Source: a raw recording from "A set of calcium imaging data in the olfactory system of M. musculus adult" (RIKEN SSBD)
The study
Two-photon GCaMP imaging in living adult mice, from sensory neurons to olfactory bulb mitral/tufted cells, comparing activity under different nasal airflows and during odors at several dilutions.

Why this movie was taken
It is one of many recordings in an odor-mixture concentration series with periodic or continuous airflow. It films mitral/tufted cells in the olfactory bulb (dendrites in glomeruli, inferred); GCaMP variant not recorded. From the file label, the odor is a valeraldehyde + amyl acetate mixture, 1:100000 (proportions unknown), with periodic airflow, one artificial sniff per 0.6 s (inferred). Both panels show the same 509 x 24 µm strip, 0.66 µm per pixel, enlarged 3x. Top: gray fluorescence, fixed contrast, gamma 0.8, lightly smoothed. Bottom: dF/F against the 41-46 s mean (4 µm blur): black no change, red +30%, yellow +80%, white +150% or more, blue -25%, cyan -50%. There are 188 frames, 0.106 s apart, each the mean of 3 scans, covering 41.0-60.8 s of a 315 s recording. Stimulus times are not recorded; the first of six presentations is inferred at about 48 s from sampled trials of the series. There is no breathing trace and no motion or bleaching correction; detector offset is not subtracted. The excerpt was not chosen for its content and may be uneventful.

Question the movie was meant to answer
Does fluorescence in this strip change around the inferred odor time or with the sniff cycle and, if so, where, when and in which direction?

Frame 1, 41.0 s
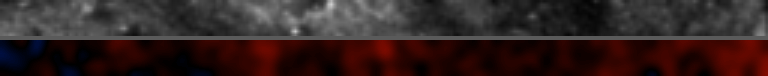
Mitral and tufted cells, the output neurons of the olfactory bulb, are being sampled here, probably through the dendritic tufts they send into glomeruli. In each glomerulus, axons of sensory neurons sharing one odorant receptor release glutamate onto these tufts, while periglomerular and other interneurons restrain both sides. Depolarisation and spiking let calcium in, and GCaMP brightens, trailing the electrical activity by tens to hundreds of milliseconds. Airflow matters because it delivers odor in pulses and, as other work shows, can itself excite mechanosensitive sensory neurons. The experiment asks whether a dilute valeraldehyde and amyl acetate mixture, carried on artificial sniffs every 0.6 s, excites or suppresses these cells.

The bulb is now presumably in its pre-odor state, about 7 s before the inferred onset. Resting fluorescence is uneven, with brighter, textured neuropil separated by dimmer stretches, which may reflect glomerular boundaries or uneven GCaMP expression. Calcium signal over much of the strip sits modestly above its own 41-46 s mean, strongest in a few central patches and at one end, while the opposite end is slightly below. That probably reflects ongoing or sniff-driven activity, though slow drift or tissue movement could also contribute; one frame cannot separate them.

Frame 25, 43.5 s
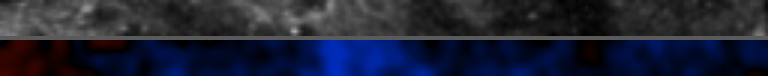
Before the inferred odor, the mitral and tufted cell neuropil is already fluctuating rapidly. In the brightest central patch, the calcium signal is about 16% above its mean at 41.4 s, some 15% below it at 41.7-41.8 s, high again at 42.1, 42.6 and 43.2 s and low once more at 43.5 s. Peaks return about every 0.6 s, so airflow pulses may be rhythmically driving sensory input; in other work, artificial sniffing of plain air excites the sensory axons of roughly half of glomeruli (PMC13116878). Because the baseline averages the whole cycle, the lows are probably troughs between bouts of activity, not active suppression.

The patch's neighbors do not simply follow it. The end beyond its flank tends to brighten when the center dims, and at 42.3 s the flank with its slanted process is still raised while the patch is slightly low. Different glomerular inputs or inhibition could produce such phase differences; rhythmic tissue movement could too. The 41.0 s pattern now looks more like one phase of this fluctuation than slow drift.

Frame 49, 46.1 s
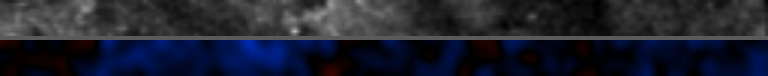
The mitral and tufted cell neuropil keeps cycling before the inferred odor, with no lasting change in its resting state. The central patch peaks 11-14% above its mean at 43.9, 44.4, 45.0 and 45.7 s, with troughs of 15-20% below it between, the deepest at 44.8 s. The spacing is a steady 0.6 s, matching the artificial sniff. Much of the strip joins the 44.8 s low and the 45.7 s high, more weakly, while the opposite end, beyond the flank, moves the other way. A shared airflow input could drive this, with inhibition or different receptor input setting the opposite phase.

The flank runs late on the same cycle: it is still raised at 44.0 s as the patch falls from its 43.9 s peak, and at 46.1 s it is still low while the patch has nearly recovered. A lag of about 0.1 s therefore explains both moments without a slower rhythm. Fine processes gain and lose contrast as brightness changes, which calcium within those dendrites or breathing-linked shifts in focus could each produce.

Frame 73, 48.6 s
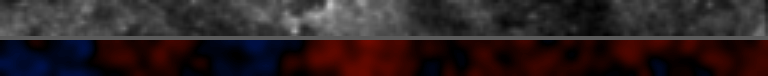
Mitral and tufted cell neuropil keeps oscillating through the inferred odor onset, with no clear odor response yet. The central patch falls about 15% below its mean at 46.5-46.6 s, peaks up to 18% above at 46.8 s and 13% above at 47.4 s, and is 18% below at 47.8 s. The peaks at 48.0 and 48.6 s, about 8-9%, are no larger than those before. At this dilution receptor activation may be weak, or odor may not have reached the epithelium.

Every peak follows the last by 0.6 s, which leaves no room for a slower rhythm. In a companion recording with a similar mixture under continuous airflow, the resting tissue shows almost no 0.6 s cycle (about 1% against 15% here), so the pulsed airflow is the likely driver rather than heartbeat or an intrinsic bulb rhythm.

Opposing phases persist: the opposite end rises about 10% during the 47.8 s trough, and the flank is raised at 48.2 s while the patch is slightly low. Its slanted process stands out then, as expected if that dendrite shares the flank's later input, although airflow could also nudge the tissue.

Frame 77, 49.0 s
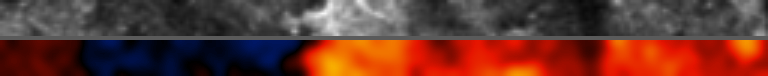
The mitral and tufted cells now give their first calcium rise that clearly exceeds the pre-odor rhythm, probably the first odor-laden sniff, about 1 s after the inferred onset. The central patch slides from about 8% above its mean at 48.6 s to roughly 15% below at 48.9 s, then jumps to about 50% above within one 0.1 s frame, with 60% in its brightest part. Tissue from there to the far end rises with it, by about 25-35%, suggesting a shared volley of sensory input.

The increase falls away over a few tens of micrometers at the patch's edge. The neighboring stretch stays about 5% low, no lower than at 48.9 s, so this is not new inhibition. The edge and a weakly responding gap farther along probably mark glomerular borders. The rise begins when the ordinary cycle would have turned upward, so odor seems to add to the airflow-paced volley. It is already several times any earlier upswing above the mean, so movement cannot account for most of it; a companion recording without the resting rhythm rises just as fast.

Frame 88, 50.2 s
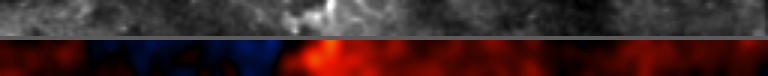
The mitral and tufted cells now respond strongly, and a second cycle supports the odor reading: the central patch averages about 125% above its mean at 49.3 s, reaching 150% in its core, falls to about 35% by 49.6 s, and is back at 120% by 49.8 s. Peaks 0.5-0.6 s apart fit repeated odor-laden sniffs, each bringing a new glutamate volley before calcium has cleared. A companion recording under continuous airflow also shows two such peaks, so pulsed odor delivery may set their timing.

Regions differ in how well they sustain it. Tissue toward the far end reaches about 75-85% at the first peak but only some 50% at the second, perhaps through sensory adaptation or recruited inhibition. Beyond the patch's edge, the flank rises about 20% and the opposite end only about 10%.

By 50.2 s the patch has fallen to about 20%, and the neighbor is slightly negative. Both falls are steep, about 90% within 0.3 s, yet the companion without the resting rhythm falls equally fast. Rapid calcium clearance and a fast GCaMP therefore explain them better than cyclic focus shift.

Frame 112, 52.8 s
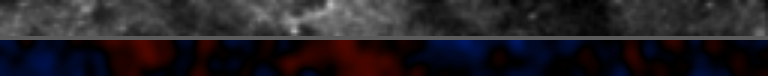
The mitral and tufted cells lose their odor response and return to the sniff-paced rhythm. A last, small odor-phase peak comes on time: the central patch turns up from about 20% at 50.2 s to 25% at 50.3 s, then sinks to baseline by 50.6 s. The next peaks, at 51.0, 51.6 and 52.2 s, reach only 11-14%, about the pre-odor height, against 120% at 49.8 s. The end of odor delivery is the simplest reason, since a companion recording under continuous airflow also stops after two large peaks; adaptation or feedback inhibition could contribute, and the stimulus end is not recorded.

The curved process at the patch's border holds its calcium longer. It stays raised through the first patch trough after odor, at 50.7-50.8 s, and is still 10-20% up at 51.1-51.2 s, so a dendrite there may keep firing or clear calcium more slowly.

Around 52.0 s the patch dips about 15% below its mean. Pre-odor troughs were equally deep, so this is not clear post-odor suppression. The opposite end rises in that dip, as it did before odor.

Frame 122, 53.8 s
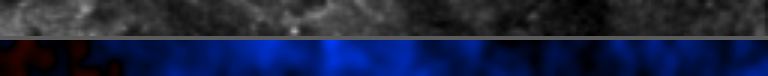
The mitral and tufted cells show no renewed odor response and stay in the sniff-paced rhythm. The central patch falls from about 5% above its mean at 52.8 s to some 17% below at 53.2 s, recovers to 7-9% above at 53.4-53.5 s, then drops about 15% below by 53.8 s, matching the 0.6 s airflow. These peaks are a little below the pre-odor 10-19%. Part of that is the whole cycle sitting about 3% lower and part a slightly smaller swing, so lingering inhibition or adaptation is possible but would be slight; slow drift could do as much.

The phases run in order: the patch peaks first, its flank stays raised at 53.0 and 53.6 s as the patch dims, and the opposite end is slightly up at 53.3 and 53.8 s, in the patch's troughs. Staggered glomerular input could do this. The slanted flank process stands out at 53.1 s, with the late flank rather than the patch, as a dendrite with later input would; some airflow-linked focus shift is still possible. The 53.8 s low is unusually widespread, yet no deeper than pre-odor troughs, so it is not clear suppression.

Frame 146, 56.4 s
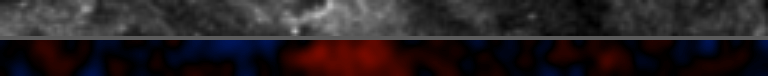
The mitral and tufted cells stay in the sniff-paced rhythm, with no second odor response more than 8 s after the inferred onset. The central patch is about 15% below its mean at 53.8 s, 7% above at 54.7 s, near baseline at 55.1 s, 17% below at 55.5 s, and about 9% above by 56.4 s. Every peak and trough between falls on the same 0.6 s cycle seen before odor, so entrainment to the airflow is now quite convincing. The broad low at 55.5 s also confirms that the one at 53.8 s was an ordinary trough.

On that cycle, the flank trails the patch by roughly 0.1 s: it is still raised at 54.7 and 55.9 s as the patch passes its peak, and has yet to rise at 56.4 s, when the patch is already high. The opposite end brightens in the 55.5 s trough. Staggered glomerular input or airflow-coupled tissue movement could produce this order. The swing is nearly as large as before odor, but its center has settled about 4% lower, which bleaching or slow drift explains at least as well as lingering inhibition.

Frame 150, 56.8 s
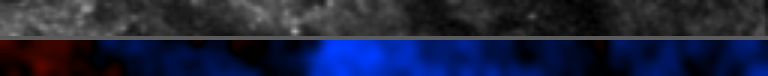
The mitral and tufted cells pass through one sniff-paced cycle from high to low, and activity appears to move along the strip as an ordered sequence. The central patch, about 9% above its mean at 56.4 s, is joined by its flank at 56.5 s. By 56.6 s the flank is at its highest, about 10%, while the patch is back near baseline. At 56.7 s the patch is about 13% low and the opposite end begins to rise, and by 56.8 s the patch is about 20% below mean, close to ordinary trough depth.

The sharp division between flank and patch at 56.6-56.7 s lies near the odor-response border, consistent with separate glomeruli receiving staggered input. The slanted process is brightest just at the flank's peak, as an active dendrite belonging to that territory would be. A compact bright spot between them neither moves nor changes much in brightness, although the neuropil around it swings, so any movement through focus is probably small.

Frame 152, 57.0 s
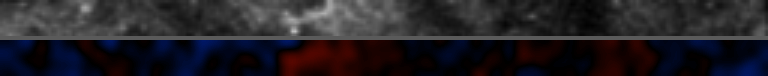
The mitral and tufted cells begin another sniff-paced cycle, as the central patch recovers from its trough about 0.6 s after its 56.4 s high. Its signal climbs from about 20% below mean at 56.8 s to baseline by 56.9 s, then to about 5% above by 57.0 s, a weaker peak than the last, while parts of the tissue beyond it rise weakly. The opposite end stays slightly raised through 56.9 s, then falls as the patch brightens.

The patch recovers in about 0.2 s after falling over about 0.4 s. Such a faster rise and slower fall would suit a calcium transient evoked by each airflow pulse. The curved process at the patch's border, scarcely visible at 56.8 s, is distinct by 56.9 s, and the raised area extends over it, slightly past the trough's edge. This process brightened strongly with odor too, so it is probably a dendrite taking part in the same volley. Because the bright spot beside it holds both place and brightness, tissue moving in depth is at most a modest contributor, though it cannot be excluded.

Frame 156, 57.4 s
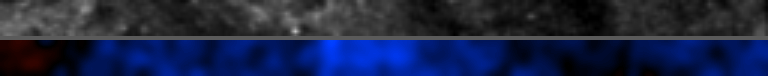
The mitral and tufted cells complete another sniff-paced cycle, repeating the same spatial order. The central patch, about 5% above its mean at 57.0 s, is at baseline by 57.1 s as its flank rises by about 5%. Tissue toward the far end also brightens slightly then. By 57.2 s the patch is about 9% below mean while the flank stays raised, and by 57.3 s the patch reaches about 20% below. That low persists at 57.4 s and spreads along most of the strip, with only part of the opposite end slightly raised.

The recurrence supports airflow-paced input reaching neighboring glomeruli at different times, with the broad low a pause between volleys. The patch falls over about 0.3 s, somewhat slower than its rise, which still suits a calcium transient without proving one. The border process fades with the patch, as a dendrite sharing its input would, and the bright spot stays put, so depth movement need not be large. Nothing here indicates a new odor response or deeper suppression.

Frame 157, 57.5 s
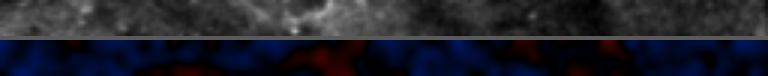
The mitral and tufted cells leave their trough and start the next sniff-paced upswing, about 0.6 s after the same step at 56.8-56.9 s. The central patch climbs from about 20% below its mean to baseline, with small areas about 5% above, within a single 0.1 s frame. Most of the strip recovers to only slightly below mean, with small spots toward the far end just above it. The opposite end loses its rise in the same step, slightly earlier in the cycle than last time.

Recovery is again quicker than the preceding 0.3 s fall, as expected if each airflow pulse triggers a brief sensory volley and calcium then clears. The curved process at the patch's border, faint at 57.4 s, is distinct again around a dark, rounded gap, perhaps an unlabelled cell body or vessel. It recovers with the patch, as a dendrite sharing that volley would, although slight depth movement could add to the change. The rise is no larger than in earlier cycles, so it does not suggest a new odor response.

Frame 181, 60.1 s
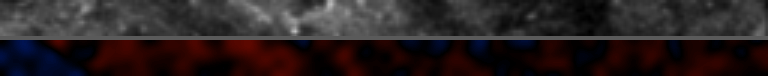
The mitral and tufted cells stay in the sniff-paced rhythm, with no renewed odor response about 12 s after the inferred onset. The central patch falls about 20% below its mean at 57.9 s, is at baseline at 58.4 s, peaks about 11% above at 58.8 s and is low again at 59.1-59.2 s. That peak matches those soon after the response faded, so it does not show recovery from adaptation. The cycle as a whole sits 4-5% below its pre-odor level. Such a small offset could reflect weak lingering suppression, but bleaching or drift would look the same.

The spatial order also repeats: the flank is raised as the patch declines at 58.4, 59.6 and 60.1 s, while the opposite end is slightly up during or just after both troughs. All these points fit a 0.6 s cycle.

The slanted process is crisp at 57.9 and 59.2 s, although the flank around it is dim, whereas the border process is strongest at the 58.8 s peak. Each process may simply have its own input timing; airflow-linked depth movement could also sharpen the slanted one.

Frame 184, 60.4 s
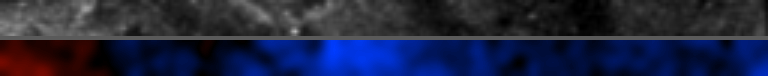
The mitral and tufted cells pass from the high to the low of another sniff-paced cycle. The central patch, slightly above its mean at 60.1 s, is about 5% low by 60.2 s, 15% low by 60.3 s and nearly 20% low by 60.4 s, matching the 59.2 s trough two 0.6 s periods earlier. Its flank again trails, still raised at 60.2 s and fading through 60.3 s. By 60.4 s nearly the whole strip is low, while the opposite end rises about 7%, a little more in places. The depth is ordinary, so this is a pause between volleys or a movement phase, not late odor suppression.

The slanted process stands out at 60.2 s and stays above its mean at 60.3 s, when tissue beside it is near or below baseline. A dendrite with its own later input could outlast its surroundings in this way. Some depth movement remains possible, since the fall spans tissue with very different odor responses, but a shared airflow pulse reaching several glomeruli would do the same.

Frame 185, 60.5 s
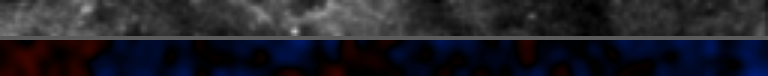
The mitral and tufted cells leave the trough and begin another sniff-paced upswing, 3.0 s, or five 0.6 s periods, after the same step at 57.5 s. The central patch recovers within one 0.1 s frame from nearly 20% below its mean to baseline, with small areas up to 5% above. Most of the strip returns to only slightly below mean. The opposite end fades but stays about 3% raised, as at 56.9 s, whereas it had already lost its rise at 57.5 s.

This timing fits a new airflow-paced volley of sensory input, and the modest recovery shows no late odor response. The patch had taken at least 0.3 s to fall from above its mean at 60.1 s to the 60.4 s low, so its rise is again the faster limb, as a calcium transient would give. The curved border process regains contrast around its dark gap together with the patch, while the bright spot stays in place. Neural activity can explain this, with depth movement a possible addition.

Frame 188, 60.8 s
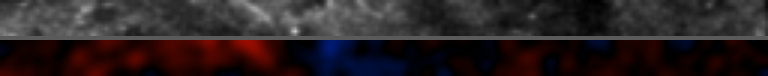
The mitral and tufted cells run through the high phase of one more sniff-paced cycle, in the usual spatial order. The central patch reaches about 10% above its mean at 60.6 s, three 0.6 s periods after the similar 58.8 s peak, and most of the strip rises with it while the opposite end dips. Tissue toward the far end is highest at 60.7 s. By 60.8 s the patch is slightly below mean, while its flank and slanted process are at their highest.

Staggered glomerular input could produce this sequence. The patch has risen in about 0.2 s and is still falling when the recording ends, so the shape again suits a calcium transient. The border process fades with the patch as the slanted one brightens with the flank, each keeping its own territory's timing; a small depth movement remains possible.

Across the recording, the clear odor-timed change is the brief, regional increase around 49-50 s. The 0.6 s rhythm precedes and outlasts it almost unchanged, and no separate odor-evoked suppression is evident beyond a slight fall in level that drift could explain.

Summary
Mitral and tufted cells receive glutamate from sensory axons in glomeruli, while local interneurons restrain both. Calcium entering active cells brightens GCaMP. From 41 s, before the inferred odor, the central patch already cycled by about ±15% with a period of 0.60 s, matching the artificial sniff. Its flank followed by about 0.1 s, and the opposite end rose during the patch's troughs. At 49.0 s, about 1 s after the inferred onset, the patch jumped about 50% above baseline and tissue from there to the far end rose 25-35%, while the neighboring stretch stayed about 5% low. The patch averaged 120-125%, with a core at 150%, at 49.3 and 49.8 s, probably two odor-laden sniffs. It fell to 35% between them, made a small third peak of 25% at 50.3 s, and was near baseline by 50.6 s. The odor ending is the simplest reason; adaptation or inhibition could add. The rhythm continued to 60.8 s with nearly the same swing, its center about 4% lower.

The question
The movie answers mostly yes. Fluorescence clearly increases around the inferred odor time, from 49.0 to about 50.5 s. The increase is strongest in the central patch, substantial toward the far end and weak in the flank; 49.0 s shows this border best. It far exceeds the ordinary high at 56.4 s. Fluorescence also varies at the 0.6 s sniff period throughout, upward and downward by region, as the 56.4, 57.5 and 60.8 s frames show. A companion recording under continuous airflow has almost no such rhythm at rest, so pulsed airflow very probably drives it. Both companions, which used a similar mixture, show the same large two-peaked rise, so an odor response is well supported. No separate odor-evoked suppression is evident: the slight later fall in level cannot be told from drift. Without recorded stimulus or breathing times, exact odor latency and sniff phase stay unknown, and airflow-driven activity is not fully separated from airflow-driven movement.

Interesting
1. The odor response drops steeply at the patch's edge, from about 125% to 20% at its maximum. The patch is roughly 60 µm wide, close to the median glomerular diameter of 78 µm (PMC12686850), so this is probably a border between glomeruli with different receptor input. I am confident of the border, less of its identity. Mapping glomeruli anatomically and presenting each odor alone would test it.

2. The response has only two large peaks, and the far end weakens from about 75% to 50% at the second while the patch nearly holds. Both companion recordings show the same regional difference, so I am fairly confident it is real. Regional adaptation or recruited inhibition could cause it; nothing here decides. Recorded odor timing, sensory-axon imaging and local inhibitory blockade could separate them.

3. The flank lags the patch by about 0.1 s and the opposite end is nearly antiphase. Staggered airflow-evoked input is the likelier cause: fine processes cycle mostly with their own territory, while compact bright spots stay in place and vary by only a few percent. Movement in depth is not excluded. A calcium-insensitive red marker, faster volumetric imaging, and changing the airflow rate would test it.

